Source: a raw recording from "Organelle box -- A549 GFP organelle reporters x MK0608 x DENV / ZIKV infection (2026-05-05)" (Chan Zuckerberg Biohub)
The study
Live human A549 lung adenocarcinoma cells, each well carrying one GFP organelle marker and one mCherry virus reporter, are imaged in 3D with or without dengue or Zika virus, and with MK-0608 (inhibitor of viral genome replication) or its solvent DMSO.

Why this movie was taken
It is one of 16 fields of the uninfected, 30 µM MK-0608 well, a drug-only control beside uninfected DMSO and Zika DMSO wells. Fields may overlap and are not independent replicates. Top left: GFP-TOMM20 (mitochondrial outer membrane), maximum projection that may miss part of the cell depth. Top right: label-free phase, one plane. Bottom left: mCherry pAL17, the Zika translocation sensor; from general knowledge, such sensors are anchored in the endoplasmic reticulum and move into the nucleus once cut by viral protease. Bottom right: merge, GFP green, mCherry magenta. Spinning-disk confocal, 0.353 µm per pixel, fixed contrast, gamma 0.7; bright parts can saturate. Four frames, at 0, 6, 12 and 18 h after the first; events between them are unseen. No bleaching, drift or focus correction.

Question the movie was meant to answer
In uninfected cells given MK-0608, what do cell number and shape, mitochondria and sensor distribution look like over 18 h, and does anything change?

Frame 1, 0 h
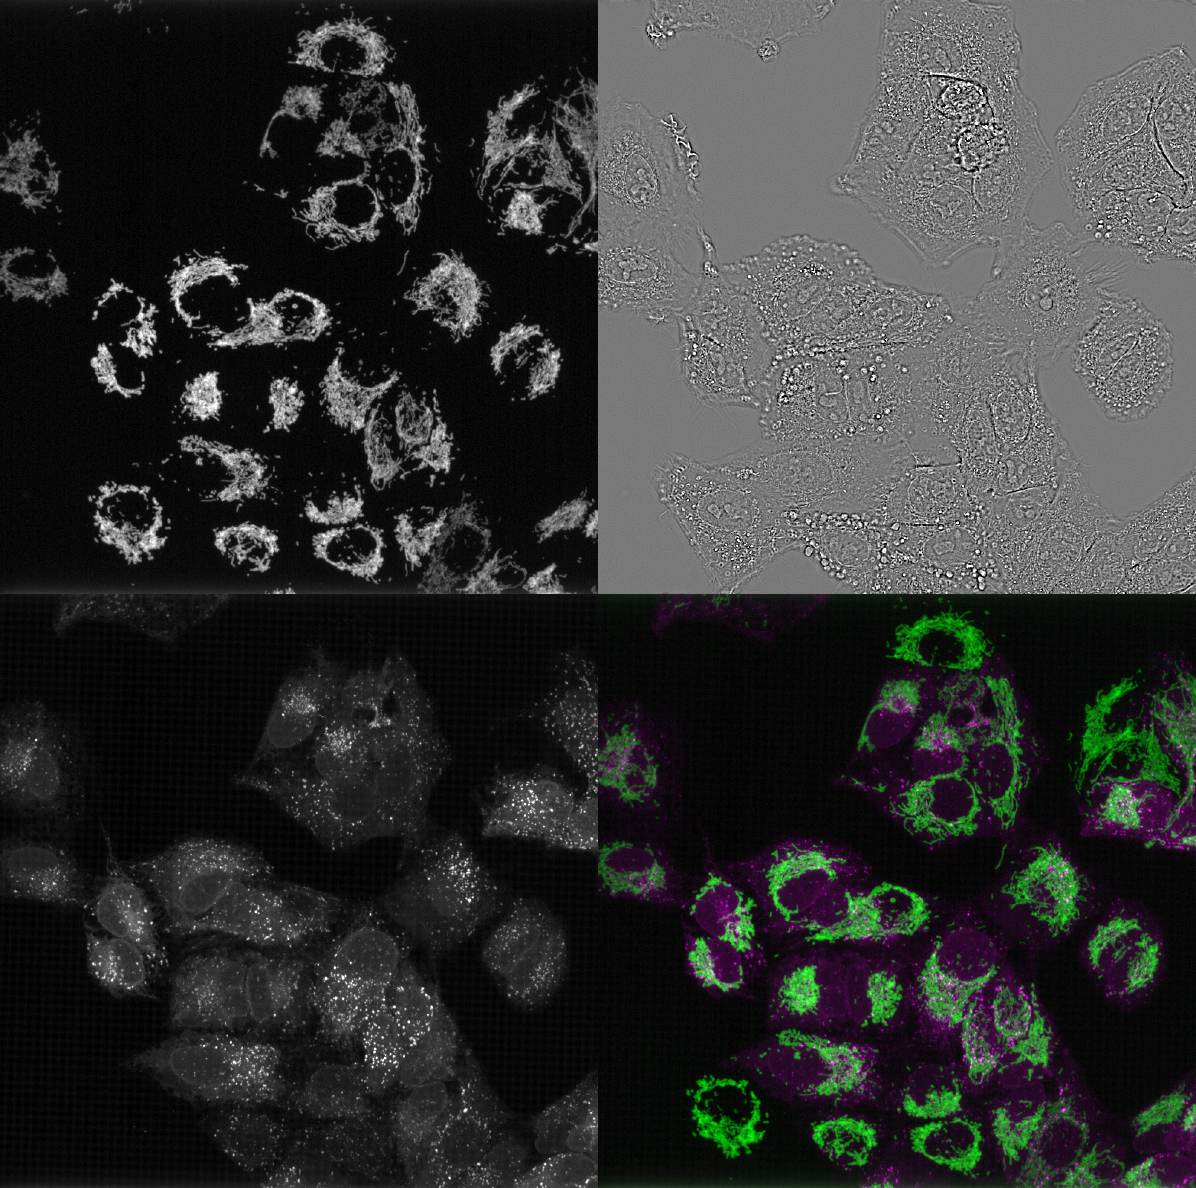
These A549 cells, an epithelial line from a lung adenocarcinoma, grow as flattened islands that spread, migrate and divide into free space. Their mitochondria, outlined by GFP-TOMM20, continually fuse, divide and travel along microtubules. The Zika sensor should stay on the ER unless viral protease frees it to enter the nucleus; with no virus here, any nuclear signal is background. MK-0608 is a nucleoside analogue, 7-deaza-2′-C-methyladenosine, aimed at the viral RNA polymerase. The related 2′-C-methyl-ATP is also incorporated, slowly, by mitochondrial RNA polymerase in vitro and then stops the chain [PMC3499576], so mitochondria and proliferation are sensible places to look for off-target effects.

At the first time point the cells look viable and cover about 70% of the field: they are well spread with thin margins, and most mitochondria form threads and dense networks around or to one side of the nucleus. In the left-centre island two cells lie with nuclei facing each other and mitochondria massed on the outer sides; a fine border runs between the nuclei, so they are probably sisters still joined at their edges. Sensor level varies greatly, and a few GFP-positive cells have almost none. It appears as cytoplasmic haze and bright puncta, possibly lysosomes or aggregates, yet many nuclei also carry a faint, smooth signal. That is the baseline without infection, so weak nuclear mCherry alone cannot mean cleavage. Refractile vesicles, perhaps lipid droplets, are already present. Two rounded, blebbed bodies roughly 15 µm across sit in the upper island, with faint threaded mitochondria over and beside them, so they are perhaps small compact cells rather than debris.

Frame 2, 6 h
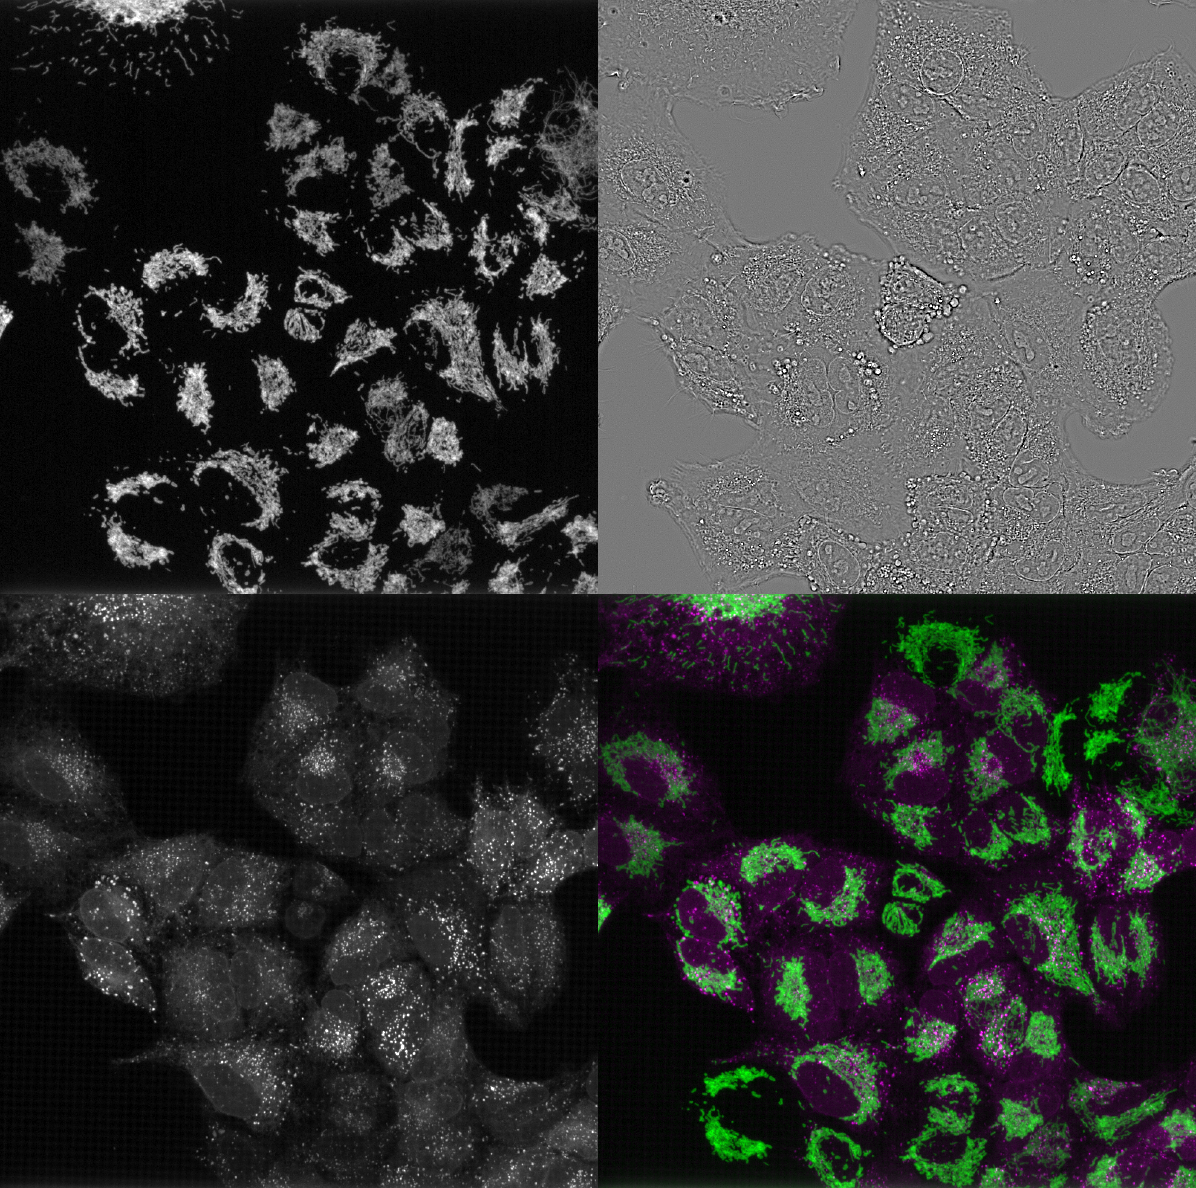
Proliferation and spreading continue under MK-0608. At the lower left, a cell almost without sensor, which had one nucleus inside one ring of mitochondria, is now replaced by two nuclei with a border between them and a mitochondrial arc on each outer side, so it has very probably divided in the interval. More separate networks also occupy the upper and right-hand islands, probably from division plus some migration, and the very broad cell whose edge was already at the upper left has advanced further into view. The islands have moved into the gaps and now touch. Between them, two small, compact cells with refractile, blebbed edges lie side by side, each with its own network around a small nucleus. They are probably daughters still respreading after an unseen mitosis. Their thread-like mitochondria argue against advanced death, though stress remains possible.

Elsewhere mitochondria are still mostly filamentous, with no general fragmentation, and the sensor keeps its cytoplasmic puncta and weak nuclear haze. The two blebbed bodies of the upper island are no longer recognizable, and flat cells with faint networks now occupy that area. They may have respread, though clearance or shedding cannot be excluded.

The facing-nuclei pair has kept its arrangement for 6 h, and the border between its nuclei is still visible, so two adherent cells fit better than one binucleate cell. The broad cell already holds a small cluster of dark bodies that leave holes among its mitochondria.

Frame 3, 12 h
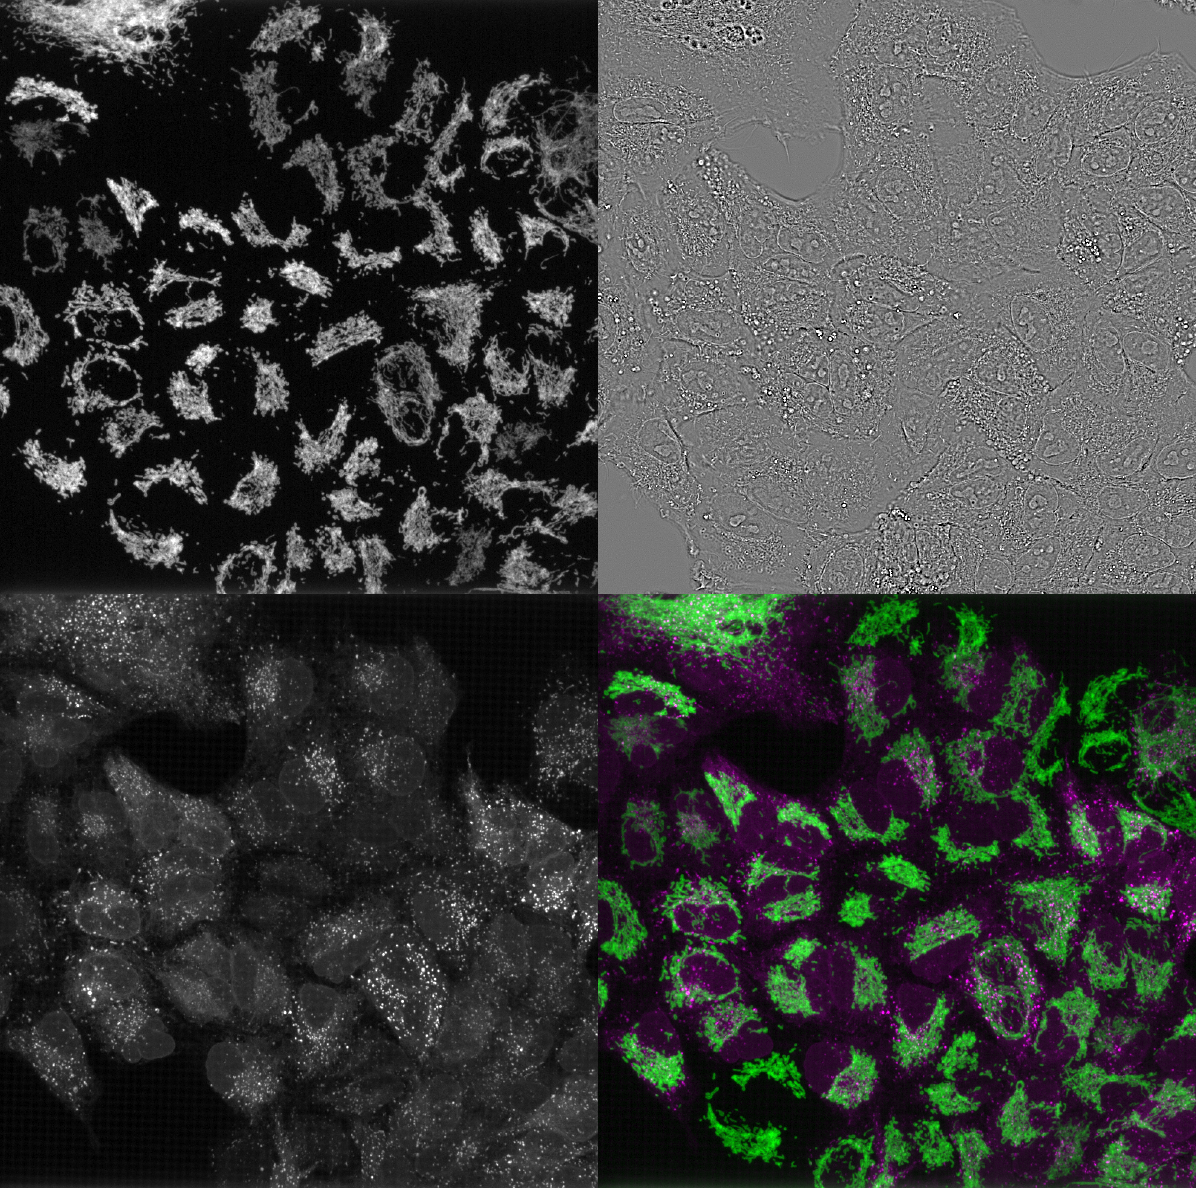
The A549 population is closing into a nearly continuous sheet, now covering about 95% of the field, so 30 µM MK-0608 is still not stopping spreading or, very probably, proliferation. The islands have joined, the right-hand notch and much of the left-hand space are filled, and cells have narrowed the upper gap to a small pocket. More mitochondrial networks are present. Where two cells with curved networks lay in the left-centre island, four nuclei now sit in two facing pairs, as if both cells divided, though migration also contributes and no mitosis was caught.

The facing-nuclei pair has become three cells. A new border splits its left partner into two, each with its own nucleus and network, while the right partner keeps one long nucleus. Its members are therefore separate adherent cells, and the left one has probably divided. Its nuclear region was already notched earlier, so the timing of its nuclear division is uncertain.

The two compact, blebbed cells are gone; two flat, sensor-poor cells nearby, their networks now apart, are probably the same daughters after respreading, which weakens the stress reading. The sensor-free pair at the lower left still lies with nuclei together.

Mitochondria remain threaded and the sensor shows no clear nuclear shift. The broad upper-left cell now shows more dark-rimmed bodies than at 6 h, several grouped near its centre, and they leave holes among the mitochondria; probably they are vacuoles that are multiplying or enlarging, though more of the cell is also in view.

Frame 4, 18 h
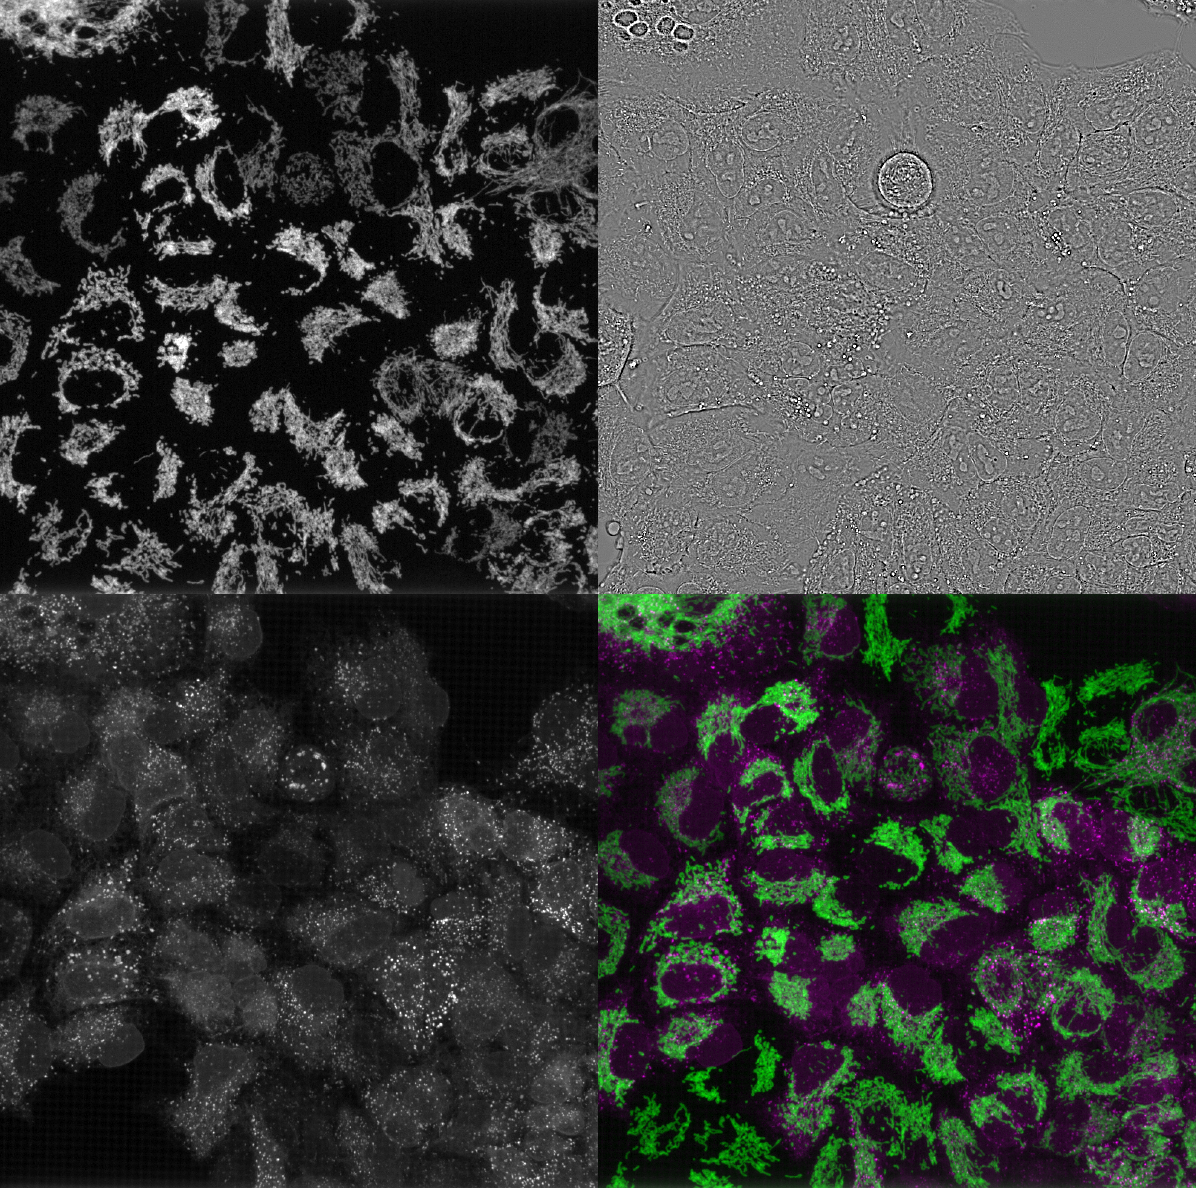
The A549 cells have nearly finished closing the sheet, covering about 98% of the field, and one now appears to be dividing. Near the former upper pocket, which neighbours have filled, a cell about 20 µm across has rounded up with a smooth, refractile edge. Its mitochondria are short pieces spread through the whole cell instead of gathered beside a nucleus. That fits mitosis, when cells detach partly and mitochondria are driven to fragment and disperse before being shared out [PMC8595210]; the lack of blebbing argues against apoptosis. It is the clearest mitotic figure so far under MK-0608, though one frame cannot show whether division completes.

The former facing-nuclei pair is now a cluster of four cells. The right partner's single long nucleus has been replaced by two, each beside its own network and separated by a border, so it too has probably divided since 12 h. Both members of the pair have thus probably given rise to two cells, which is hard to reconcile with one binucleate, arrested cell.

Cells have also moved into the lower-left gap. Most mitochondria stay threaded; one member of the new four-cell cluster has a bright, clumped network, too isolated to imply a drug effect. Sensor puncta and weak nuclear haze persist without a general nuclear shift.

The broad upper-left cell now has fewer, larger dark-rimmed bodies, up to about 7 µm across. They exclude both TOMM20 and the sensor haze that fills nuclei, and a smooth nucleus is visible beside them, so swollen, perhaps fused, vacuoles are more likely than abnormal nuclei.

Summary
A549 cells spread, migrate and divide until neighbours limit free space, while TOMM20-marked mitochondria remodel with cell shape. Under MK-0608, islands of thin, well-spread cells covering about 70% of the field at 0 h advanced and touched by 6 h, merged by 12 h and formed a sheet covering about 98% by 18 h, leaving a gap at the upper right. Separate mitochondrial networks rose, by eye, from about 35 to 65 or more, outpacing the gain in covered area, so the cells became more crowded; migration contributed, but division very probably did too. A sensor-free cell with one nucleus became two by 6 h, and an adherent facing-nuclei pair became three cells by 12 h and four by 18 h. Two compact, blebbed cells at 6 h had probably respread by 12 h, and a smooth, rounded cell with dispersed mitochondria at 18 h was probably in mitosis. Most mitochondria stayed threaded. The sensor kept its cytoplasmic puncta and faint nuclear haze, with no general move into nuclei, as expected without viral protease. One very broad cell developed large, probably vacuolar bodies, the first of them visible at 6 h.

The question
Largely answered for gross behaviour. Cells filled the field and probably multiplied, so MK-0608 caused no obvious general arrest or death here. Network number, counted the same automatic way, rose about 1.8-fold in this field and 1.5-fold in a second drug field, against 1.4- to 1.7-fold in three uninfected DMSO fields, which started sparser; the growth seen here is therefore what untreated cells also do. Mitochondria remained mostly filamentous, with no sign of more fragmentation than in the DMSO fields. Smooth nucleus-sized sensor signal ended near its starting level here and did not rise in the DMSO fields, whereas it rose by about half in a Zika-infected DMSO field, where bright nuclei appeared by 12 h. Weak nuclear signal and puncta therefore occur without infection, but bright, smoothly filled nuclei do not appear in this field. One well per condition, fields that may overlap and unequal starting densities cannot exclude a mildly slower division rate or a small mitochondrial effect. TOMM20 shows shape, not respiration or mitochondrial DNA, and 6 h gaps hide most divisions and deaths.

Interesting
The very broad upper-left cell shows a small cluster of dark bodies at 6 h, more at 12 h, and fewer, larger ones at 18 h that exclude both markers and lie beside an intact-looking nucleus. Fusing endolysosomal vacuoles in a polyploid or senescent cell are possible. Confidence is moderate to high for vacuoles, low for cause. Smaller dark bodies also appear in the second drug field, and vacuolated cells occur in DMSO fields too, so a drug effect is not established; LAMP1, DNA and senescence stains across both wells would test this.

The facing-nuclei pair looks binucleate at first, with mitochondria on its outer sides for at least 6 h, but a border separates the nuclei from 0 h and the pair becomes four cells by 18 h. Sister cells can evidently stay pressed together for hours and probably divide again in place, so facing nuclei alone do not show failed cytokinesis. Confidence is moderate to high, limited by the 6 h gaps; membrane and DNA labels with minutes-scale imaging would confirm it.

One nearly sensor-negative cell at the lower left at 0 h becomes two by 6 h, still paired at 12 h, and several such networks lie there at 18 h. The first two are probably its daughters, inheriting a silenced or absent sensor; in infected wells such cells could be scored falsely negative. Confidence is moderate to high for that division and low for the later cells, since migration also fits; lineage tracking and sorting sensor-low cells for regrowth would test it.

